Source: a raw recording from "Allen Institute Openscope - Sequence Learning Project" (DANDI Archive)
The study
Head-fixed mice on a running wheel passively watch three 2 s greyscale natural movie clips (A, B, C) while two-photon microscopy images four visual cortical areas at two depths each. Random-order sessions come before and after training on a fixed A-B-C sequence. The study asks whether cortical neurons come to predict a learned sequence, and whether this is common to several areas.

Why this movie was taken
It is one of many recordings, not chosen for what it shows. It is a random-order session with grey screens and no earlier A-B-C training on record, 53 min in. Awake female mouse 688426 (141 days; Cux2-CreERT2;Camk2a-tTA;Ai93 GCaMP6f), posteromedial visual cortex (PM), 161 µm deep. GCaMP6f in upper-layer excitatory neurons brightens when a cell fires. Left: fluorescence. Right: same field as dF/F against each pixel's median in this clip, black 0% to white +30%; flickering speckle is noise. 142 frames over 59.32 s (about 0.42 s each, 4 raw frames averaged), 1.2 µm pixels, motion-corrected, smoothed, single plane. Stimuli change every 2 s, at 0.8 s, 2.8 s and so on; grey at 8.8, 14.8, 20.8, 24.8, 38.8, 46.8 and 50.8 s. Recorded running speed is 0 cm/s throughout. Averaging and noise limit brief or weak signals.

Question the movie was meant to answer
Which cells in this PM field, if any, change in brightness, when, and is there any relation to the clips or grey screen before sequence training?

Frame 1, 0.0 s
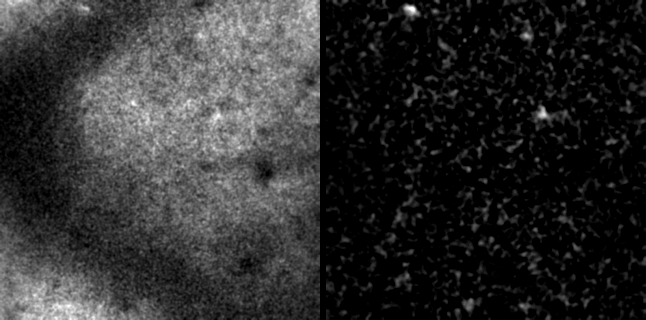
This field holds layer 2/3 excitatory neurons of PM, a higher visual area that receives much of its drive from primary visual cortex, along with their dendrites, incoming axons and vessels. When a neuron fires, calcium enters through voltage-gated channels and binds GCaMP6f, which brightens within tens to hundreds of milliseconds and fades over roughly a second or less, so each 0.42 s frame blurs together any spikes within it. Labelled neurites packed between the cell bodies probably give the diffuse glow. The broad dark band curving around it is probably the shadow of a surface vessel whose blood absorbs light, and the small dark spots may be penetrating vessels, so silence there cannot be read as inactive neurons.

The experiment asks whether these cells respond to particular clips, or to grey, before any sequence has been learned. The mouse is stationary, which removes running as a cause of activity.

Activity is sparse now: two compact sites stand clearly above their medians, one near the top edge within the shadowed side and one in the brighter tissue, with a weaker third candidate. They are probably somata or thick dendrites that fired just before or during this frame. The first listed stimulus change is still 0.8 s away, so a single frame cannot link them to a clip.

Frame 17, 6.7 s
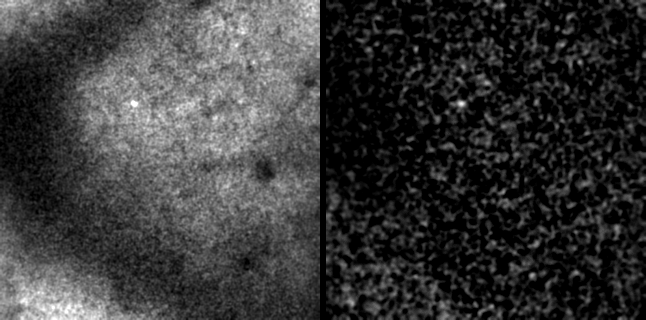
The PM neurons fire in isolated, brief bouts, with different sites active at different moments. The site in the bright tissue that was clear at the start is in the speckle by 1.3 s, as expected when firing stops and calcium is cleared. The one near the top edge fades but fires again at 1.7 s, 0.9 s into clip A, much as it did 1.2 s into the previous A.

The strongest burst comes at 2.5 s, 1.7 s into clip A: a soma-sized site at the vessel shadow's edge far exceeds the 30% scale and is gone one frame later. A site cut off by the top edge is bright at 3.4 to 3.8 s, early in clip B. At 4.6 s, 1.8 s into B, a compact site lights up in the tissue beyond the vessel shadow and has faded by 5.5 s. Each is probably a different soma or dendrite firing a short burst.

A compact spot that was visible from the start now rises modestly above its own median. Its steady brightness probably reflects high resting calcium or indicator level.

The diffuse signal is low at 4.6 s and about 4% higher now. Clips play throughout, so shared neuropil input may vary within and between clips. With one presentation of B and few of A, none of these events yet establishes a stimulus response.

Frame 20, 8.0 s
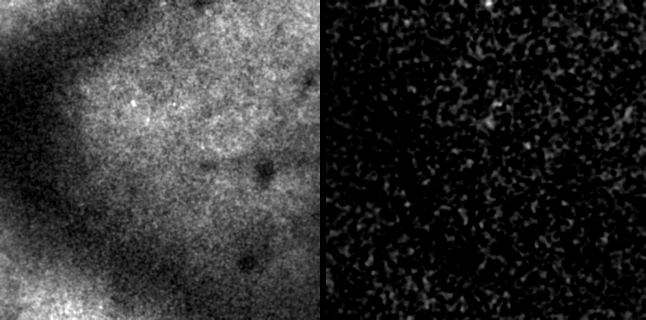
A small group of PM neurons or their processes probably fires partway through the clip that began at 6.8 s. A roughly soma-sized site in the bright tissue is not distinct at 7.2 s, is clear at 7.6 s and is weaker but still present at 8.0 s. That quick rise and slower fade fits a short burst followed by calcium clearance, and persistence across two frames makes noise unlikely. A smaller spot beside it is up in both frames, perhaps its dendrite or a neighbour, and another compact spot farther off also lasts through both. A site at the top edge brightens too, though tissue movement could contribute there.

The compact, steadily bright spot is back in the speckle by 7.2 s, so its earlier rise is weak evidence of firing. The diffuse signal is lower by 8.0 s, so these sites are not riding on a shared rise. The main burst appears within about 0.8 s of clip onset, but one presentation cannot distinguish a response to the clip from spontaneous firing.

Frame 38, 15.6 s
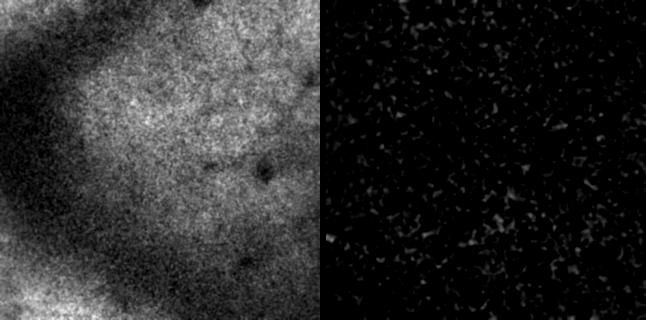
Two PM neurons probably fire strong bursts in turn as clip B gives way to clip C. At 12.6 s, 1.8 s into B, a compact site beyond the vessel shadow far exceeds the 30% scale; it is the site that fired at 4.6 s, also 1.8 s into B. That is the first hint that a cell here follows a particular moment of a clip. At 13.0 s, just after the change, a soma-like site in the bright tissue takes over and has returned to the speckle by 13.4 s. It lies near the small group active at 7.6 to 8.0 s but does not match it, and it may answer the end of B or the onset of C. A third site beyond the shadow rises weakly at 11.4 to 11.8 s, early in B, as it did at 3.4 s.

By 14.3 s, late in C, a different set has risen, with one site near the vessel shadow and two deeper in the bright tissue; two of them last to 14.7 s. PM also fires without a clip: a weak site stays up from about 9.7 to 10.9 s in grey.

The late-C sites are gone at 15.6 s, after grey returns. The diffuse signal is low then and at 9.3 s, both early in grey, and higher in the clip frames between. Reduced visual drive to neuropil could explain this, but two grey periods are too few to tell.

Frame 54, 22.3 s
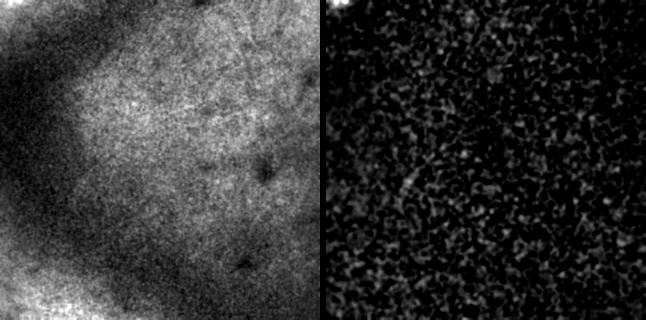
PM neurons now repeat bursts at set moments of the clips, which makes visual drive a better explanation than chance. At 18.5 s, 1.7 s into clip B, the cell beyond the vessel shadow fires for the third time at this point of B, once in each presentation. At 18.9 s, as B ends, a soma-sized site in the bright tissue exceeds the scale; it is the cell that followed B at 13.0 s. At 19.8 to 20.2 s, 1.0 to 1.4 s into clip C, a site a few cell widths away is bright, where a cell fired during C at 7.6 s. At 20.6 s the cell near the shadow that fired late in C at 14.3 s fires again.

The steadily bright spot and the vessels stay in place, so tissue movement cannot explain these switches. The neighbours probably take turns because each prefers a different moment of the clips, not because one drives the other.

Earlier, as grey ends, sites beyond the shadow and at the opposite edge are bright at 16.4 to 16.8 s and gone by 17.7 s. From 21.5 to 22.3 s, again in grey, tissue at the corner beyond the shadow brightens, though edge motion is possible. The diffuse signal is low at 21.0 s, just after grey onset, and has recovered by 22.3 s, so any loss of neuropil drive in grey is probably transient.

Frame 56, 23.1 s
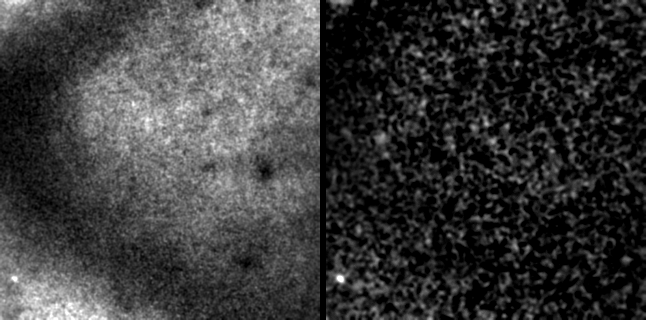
One PM neuron or thick dendrite beyond the vessel shadow probably fires a strong burst around the switch from grey to clip C at 22.8 s. Its compact site is absent at 22.3 s, exceeds the 30% scale at 22.7 s and remains bright, slightly smaller, at 23.1 s. It also stands out in the fluorescence itself, so noise is not a good explanation. The same site was bright at 16.4 to 16.8 s, again in the last part of a grey period and across the next clip's onset, but not at the end of the first grey. It may therefore prefer late grey, or answer the return of a clip, or fire spontaneously at these times.

A weaker site in the bright tissue also rises at 22.7 s but is gone by 23.1 s. The diffuse signal climbs by about 1% between these frames, probably as clip C renews shared neuropil input, but the site stands far above that rise. The faint streak from 22.3 s shrinks to a spot at the same place before disappearing, which modestly supports a dendritic calcium signal. The brightening at the corner weakens over these frames, consistent with calcium clearance, though edge motion could still explain it.

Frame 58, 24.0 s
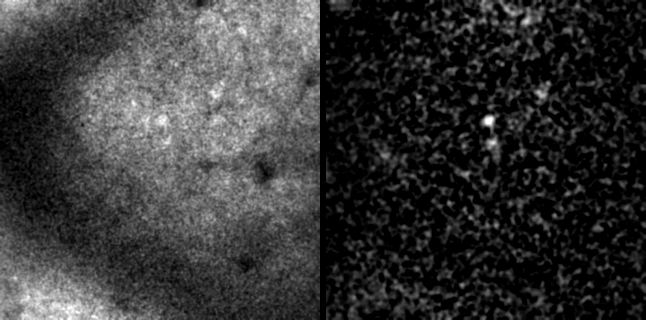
One PM neuron or thick dendrite in the bright tissue probably answers a particular part of clip C. Its compact site is in the speckle at 23.1 s, exceeds the 30% scale at 23.6 s and remains bright at 24.0 s, 0.8 to 1.2 s into C. The same site fired at this stage of C at 7.6 to 8.0 s and 19.8 to 20.2 s, and more weakly at 13.9 s, so all four C presentations have raised it, while A, B and grey have not. In other recordings most AM and PM neurons fire in restricted segments of a movie [PMC10619982], and this cell behaves that way.

By 24.0 s a weaker site just below it has risen, as has a two-lobed site farther off, perhaps neighbours driven slightly later in the clip or dendrites. The strong site beyond the shadow disappears by 23.6 s, as expected when a short burst ends and calcium is cleared. The fine structure of the tissue matches its usual appearance, so a large focus shift is unlikely. The diffuse signal peaks at 23.6 s, about 3% above its median, and then falls, so shared neuropil input also rises early in this clip.

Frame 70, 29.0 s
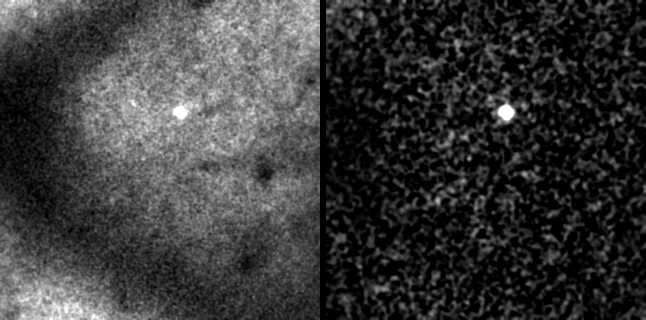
PM neurons fire in different groups at set moments of the clips and of grey. At 24.4 s, 1.6 s into clip C, the largest group so far is active: several sites across the bright tissue exceed the scale together, including weakly the cell near the vessel shadow that fired late in C at 14.3 and 20.6 s. Nearly all have faded within one or two frames, as short bursts should.

PM then fires without a clip. A site near the shadow rises at 25.7 s, 0.9 s into grey, and stays bright to 26.9 s before vanishing; it was also weakly raised at the end of the grey before 16.8 s. A second site is bright at 26.1 to 26.5 s and stands out in the fluorescence. These cells may prefer grey or respond slowly to clip offset.

In clip B, a site beside a small dark vessel fires at 27.8 s. At 28.6 s the cell beyond the shadow fires late in B for the fourth time in four presentations. At 29.0 s, as B ends, the soma-sized cell that did so at 13.0 and 18.9 s becomes the brightest structure in the bright tissue. Clip A follows this time, not C, so the end of B is a better explanation than C's onset.

The diffuse signal falls through grey and rises again only about 1 s into the clip, as slowly recovering visual drive to neuropil might.

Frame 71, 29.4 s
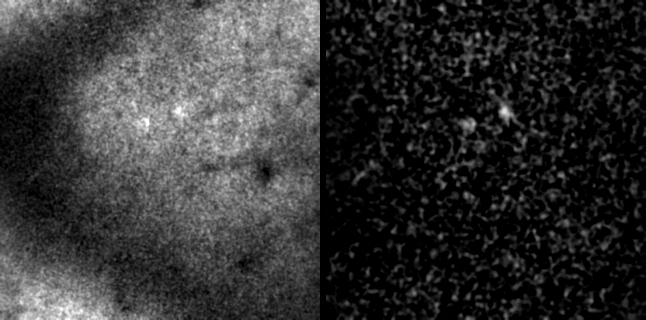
The PM neuron that fired as clip B ended has probably stopped its burst and is clearing calcium, while a neighbour becomes active early in clip A, which began at 28.8 s. The first cell's site falls from about 35% to about 20% above its median within one frame. GCaMP6f can fade this fast after a brief burst. Faint streaks now leave the site in opposite directions, possibly its dendrites still holding calcium, though they barely exceed the speckle.

A second soma-sized site a few cell widths away, in the speckle at 29.0 s, is now moderately raised and also visible in the fluorescence. It is weaker than the first cell was at its peak, so it may have fired fewer spikes or only just begun.

The steadily bright spot dims, perhaps because its own calcium is lower, but the fine structure of the field looks as usual, so a large depth shift is not a good explanation for both changes. The first cell has now followed three of four B presentations, whereas nothing yet links its neighbour to clip A.

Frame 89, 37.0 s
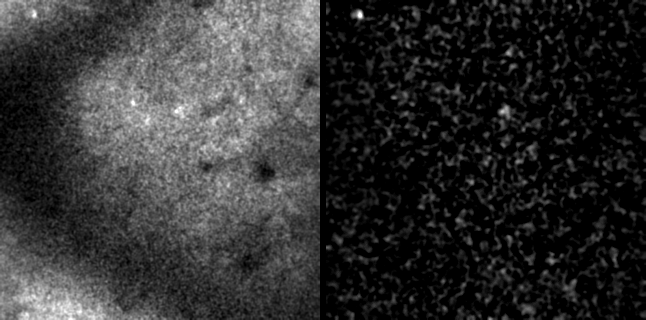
Several PM neurons repeat their bursts at the same moments of clips A and B, so visual drive explains them better than spontaneous firing. The cell beyond the vessel shadow fires at 34.5 to 34.9 s and again at 36.6 to 37.0 s, each time starting 1.7 to 1.8 s into clip B and fading after the change. It has now done so in all six B presentations. The soma-sized cell in the bright tissue that fires as B ends is bright at 34.9 s, when another B follows, and modestly raised at 37.0 s, when A follows. Since B has now been followed by C, A and B, this cell probably answers the last part of B or its offset, not the next clip.

Clip A has its own cells. The neighbour raised at 29.4 s peaks at 29.9 s and is quiet by 30.7 s. At 30.3 s, late in A, several other sites are up, one of which also fired in grey at 26.1 s. At 32.4 s, 1.6 s into the next A, the cell at the shadow's edge fires as it did at 2.5 s. A site beyond the shadow follows at 32.8 s.

The steadily bright spot exceeds the 30% scale at 32.0 s and is much lower by 33.2 s. Its rise stands well above a slight diffuse increase, so the site probably belongs to a living, firing cell.

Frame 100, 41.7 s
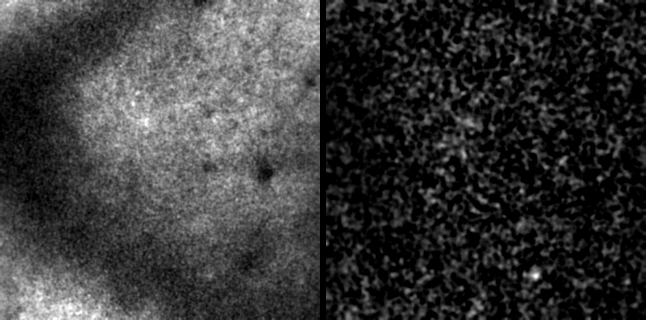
One PM neuron near the vessel shadow probably fires a sustained bout that fills most of a grey period. Its soma-sized site is in the speckle at 38.7 s, bright at 39.5 s, still clear at 41.2 s and gone by 41.7 s. Staying up this long fits repeated spiking better than one brief burst. It is the cell that fired at 25.7 to 26.9 s, also starting 0.7 to 0.9 s after grey onset; it rose weakly in the first two greys, was silent in the grey from 20.8 s, and has never risen within a clip except as a tail after grey. It probably prefers grey or is released when the clips stop, and its late, prolonged rise fits a brief offset response poorly.

The top edge brightens over the same frames, as it did in earlier greys, so edge cells may share this preference, though slight movement is possible there.

At 38.3 to 38.7 s, late in clip A, a deeper site is bright at the shadow's edge. This is the cell that fired late in A at 2.5 and 32.4 s. The rise at 41.7 s is displaced from it and is probably another cell. The diffuse signal rises at 41.2 to 41.7 s, soon after clip A replaces grey, as returning visual drive would predict.

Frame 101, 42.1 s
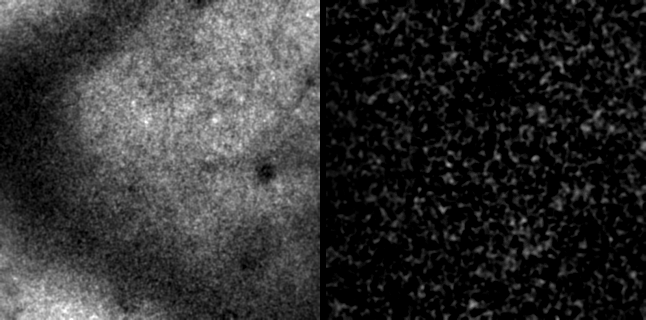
No PM neuron in this plane is firing strongly enough to detect 1.3 s into the clip A that began at 40.8 s. The deeper compact site raised at 41.7 s is back in the speckle, and no soma-sized site replaces it. Calcium clearance after a few spikes could explain a loss within one frame. The diffuse rise across the bright tissue has also largely gone, falling by about 2%, so the shared neuropil input that followed clip onset was brief rather than sustained through the clip.

The steadily bright spot is dimmer than usual, perhaps because its own calcium is low, but the tissue's fine structure matches its usual appearance about as well as at 41.7 s. A large depth shift is therefore unlikely, and the 41.7 s site was probably real firing. The cells of this field have been brief and tied to particular moments, so a quiet frame between them is expected; weak or single-spike responses could also be missed.

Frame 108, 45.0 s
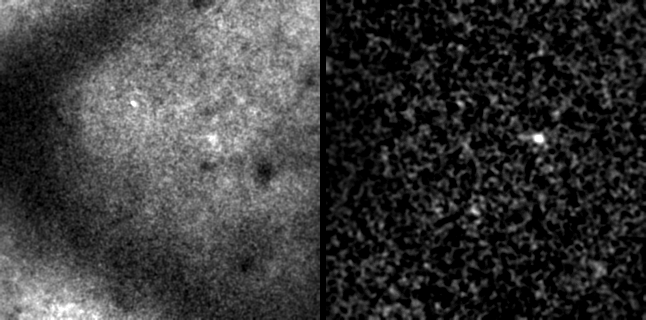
Several PM neurons fire brief bursts in quick succession, mostly at moments of the clips where the same cells fired before. At 42.5 s, 1.7 s into clip A, the cell at the vessel shadow's edge gives its strongest burst yet, with a short tail that may be its dendrite. It also fired late in A at 2.5, 32.4 and 38.3 s. Two sites beyond the shadow rise with it, and one of them fired at 32.8 s as an earlier A ended. By 42.9 s the main site has shrunk; it is quiet by 43.3 s, as expected when calcium clears.

At 43.3 s, 0.5 s into clip C, a site beside the small dark vessel is bright. It fired at 27.8 s during B, so it is not tied to one clip. At 44.2 to 44.6 s, 1.4 to 1.8 s into C, the bright-tissue cell that was active at this stage of C at 24.0 to 24.4 s fires again. The cells that usually fire midway through C and near the shadow late in C stay silent, so clip-linked firing can fail on single presentations.

At 45.0 s, just after the next A begins, that cell is quiet and a neighbour a few cell widths away is bright for the first time, so its link to A is unknown. Each repeating cell thus keeps its own delay within its own clip.

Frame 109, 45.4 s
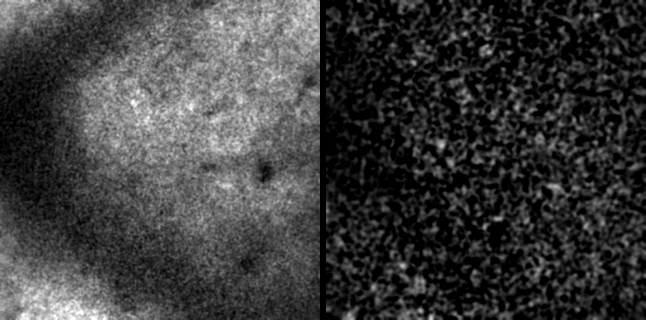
The PM neuron that was bright at 45.0 s has probably ended a short burst and is clearing calcium, 0.6 s into the clip A that began at 44.8 s. Its site falls from far above the 30% scale to a faint, roughly ring-shaped remnant at the same place. A ring would suit a soma whose nucleus excludes GCaMP6f, but this one barely exceeds the speckle. The short process beside the cell, perhaps a dendrite, is lost too, as is the weaker deeper site.

No comparably strong cell takes over. Instead the diffuse signal across the bright tissue reaches its highest level so far, about 3% above its median, after climbing since 43.4 s. This probably reflects shared neuropil input, as neurites and incoming axons become active together while few somata in the plane burst; because the climb began during clip C, the onset of A cannot be its only cause. A small elongated site rises weakly, but it hardly exceeds the speckle. The fine structure of the tissue is as clear as usual, so a depth shift is not a good explanation for the cell's rapid loss or for the shared rise.

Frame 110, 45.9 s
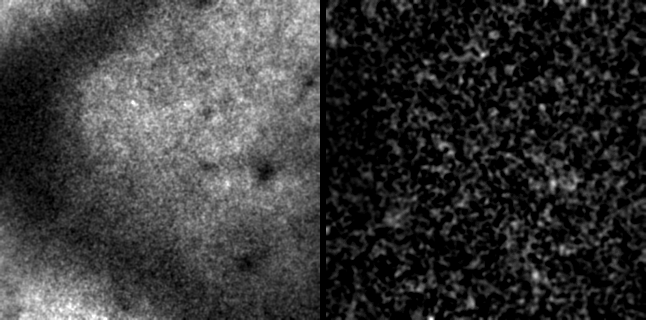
PM remains nearly quiet 1.1 s into the clip A that began at 44.8 s: no neuron in this plane fires a burst like the one at 45.0 s. The faint ring left by that cell is no longer distinct, which fits completed calcium clearance without renewed spiking.

The diffuse signal is falling from its peak but is still about 2% above its median, so shared neuropil input outlasts the burst. A deeper spot rises modestly at the place that brightened at 41.7 s, 0.9 s into the previous A. Two weak rises at nearly the same moment of A suggest a cell driven by that part of the clip, but they are too few to be sure.

The small elongated site from 45.4 s and a faint ring between it and the small dark vessel barely stand out from the speckle, so they are weak evidence of firing. The tissue's fine structure looks as usual, so focus need not be invoked. The clip recruits no clear group of cells at this moment, though weak firing could be missed.

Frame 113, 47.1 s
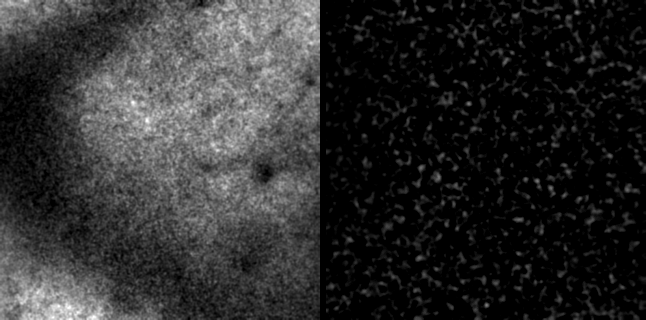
PM falls silent by the end of the clip A that began at 44.8 s and stays silent 0.3 s into grey: no neuron in this plane fires strongly. The cell at the vessel shadow's edge, which fired late in A at 2.5, 32.4, 38.3 and 42.5 s, is not raised at 46.3 or 46.7 s. It also failed late in A near 6.5 s, so its response is selective but not obligatory. The small elongated site and the faint ring beside it are back in the speckle by 46.3 s.

The diffuse signal drops at 46.3 s, holds at 46.7 s and is lowest at 47.1 s, about 1.5% below its median. The first drop comes before grey and probably ends the shared rise that peaked at 45.4 s; the second follows clip offset, as it did in earlier greys, and fits loss of visual drive to neuropil. No cell answers this grey onset promptly, but the cell that fired in earlier greys started only 0.7 to 0.9 s after onset, so it is too early to judge its response.

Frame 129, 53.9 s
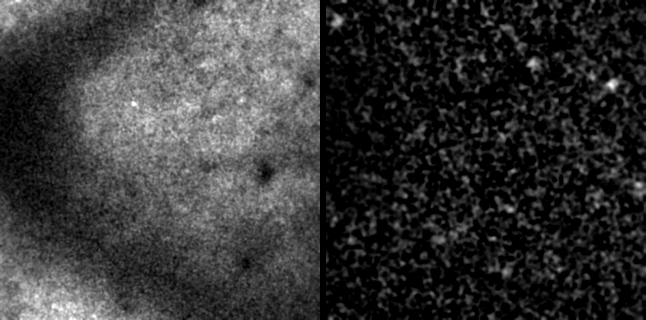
PM neurons stay quiet through the rest of the grey and then fire in a familiar order around clip B. At 49.6 s, 0.8 s into B, a compact site beyond the vessel shadow far exceeds the scale, where weaker rises marked early B at 3.4, 11.4 and 33.7 s. At 50.5 to 50.9 s a second cell beyond the shadow fires late in B, as in every earlier B. At 50.9 s the soma-sized cell in the bright tissue fires as B ends. Grey follows this time; it has now fired before C, A, B and grey, so it probably answers the last part of B or its offset.

The cell that fired in earlier greys is bright from 51.7 s, 0.9 s after grey onset, to 53.0 s, around the next clip's start. It stayed silent in the previous grey, as it did in the one from 20.8 s, so grey alone does not reliably recruit it; the preceding clip or internal state may matter. A site beside the small dark vessel also rises at 51.7 s.

By 53.9 s, 1.1 s into B, both are quiet. The early-B site is modestly up again with two sites in the bright tissue, one of which rose during B at 3.4 to 4.2 s. The diffuse signal is low through most of this grey and higher then, as visual drive to neuropil would predict.

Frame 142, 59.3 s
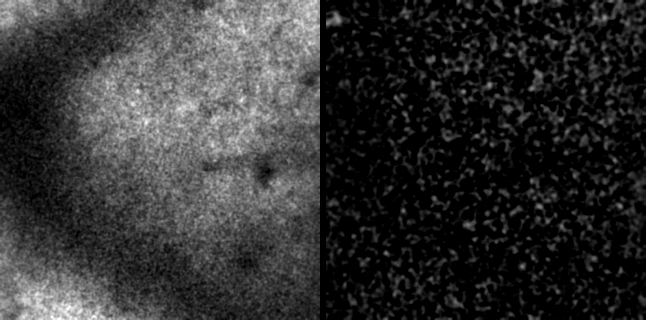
PM neurons again fire at their own moments of B, C and A, then fall nearly silent by 59.3 s. At 54.7 s, late in B, the cell beyond the vessel shadow fires for the eighth time in eight complete B presentations, always 1.7 to 1.9 s in. At 55.1 s, as B ends, the bright-tissue cell follows, its seventh time in eight. A weaker rise near the same moment of B lies about 8 µm from a cell active late in C, so it is probably a neighbour or process.

In clip C, the cell that prefers its middle rises weakly at 56.0 s. At 56.4 s two late-C cells fire together, one in the bright tissue and one at the shadow's edge; the second is still up at 56.8 s. At 58.5 s, 1.6 s into A, the cell at the shadow's edge that favours late A fires. A corner site rises weakly at 59.3 s, 0.5 s into B, where early-B firing was seen before, so a real response is more likely than edge motion.

Over this minute, PM before sequence training shows sparse firing in which several cells prefer one clip at one moment, and one prefers grey. The reliability of the late-B cell, with no firing at this delay in A, C or grey, makes spontaneous firing alone a very unlikely explanation.

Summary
Layer 2/3 excitatory neurons in PM receive visual and other cortical input. When they spike, calcium enters and GCaMP6f brightens, so each transient reports probable firing blurred over about 0.42 s. In this stationary mouse, activity was sparse and brief: most sites brightened for one or two frames and faded, as expected from short bursts followed by calcium clearance. The bursts were not random. Many sites fired repeatedly, each at its own moment of one clip.

One cell beyond the vessel shadow fired 1.7 to 1.9 s into clip B (4.6, 12.6, 18.5, 28.6, 34.5, 36.6, 50.5 and 54.7 s). A cell in the bright tissue fired as B ended (13.0, 18.9, 29.0, 34.9, 50.9 and 55.1 s, weakly at 37.0 s). Other cells favoured the middle of C, late C, late A or early B. One cell near the shadow fired in grey, with long bouts at 25.7–26.9, 39.5–41.2 and 51.7–53.0 s. The diffuse signal, probably from neurites, averaged about 1% lower in grey than in clips, mainly soon after grey began, but it also varied within clips. The tissue's fine structure and position stayed steady, so large focus shifts do not explain the bursts, though small ones cannot be excluded. Some compact sites may be dendrites rather than somata.

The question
Largely answered. Cells changed in brightness, and several did so in clear relation to the stimuli before any sequence training. The late-B cell fired in all 8 complete B presentations and at that delay in none of the 21 others. The B-end cell followed 7 of 8 B presentations and no other stimulus, whether C, A, B or grey came next. A cell at the shadow's edge fired late in 5 of 8 A presentations. A mid-C and a late-C cell each fired in 5 of 6 C presentations, and in no others at those delays. The grey cell rose in 5 of 7 greys, two of them weakly, and not in clips beyond the tail after grey. More sites followed a stimulus than shuffling the order of the clips produced. This fits other recordings, in which most AM and PM neurons fire in restricted segments of a movie [PMC10619982].

Not every response was reliable, and some bursts (such as 43.3 and 45.0 s) had no clear link to a clip. Each stimulus came only 6 to 9 times, so weaker preferences could be missed. Nothing here tests learning; the clip tuning exists without it, and any later predictive signal would have to be separated from it.

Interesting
1. The B-end cell fires about 2.2 s after B begins, whatever follows. It could answer B's last frames, with delayed calcium, or B's offset. Because the next stimulus was random, it is not signalling which clip comes next. I am confident of the link to B, unsure which of the two it is. Cutting B short or extending its last frame would separate them.

2. The grey cell starts 0.7 to 0.9 s into grey and lasts until the clip returns, but was silent in the greys from 20.8 and 46.8 s. It could be released from suppression by clips, prefer grey, or depend on internal state. I am fairly sure of the grey link, not of its cause. Longer greys with pupil recordings would help.

3. Neighbouring cells seemed to take over from one another at 18.9–20.2 s. Their separate preferences for the end of B and the middle of C explain this, so local inhibition is not needed. I am confident of the clip preferences. Comparing the pair across many clip orders would show whether any coupling remains.

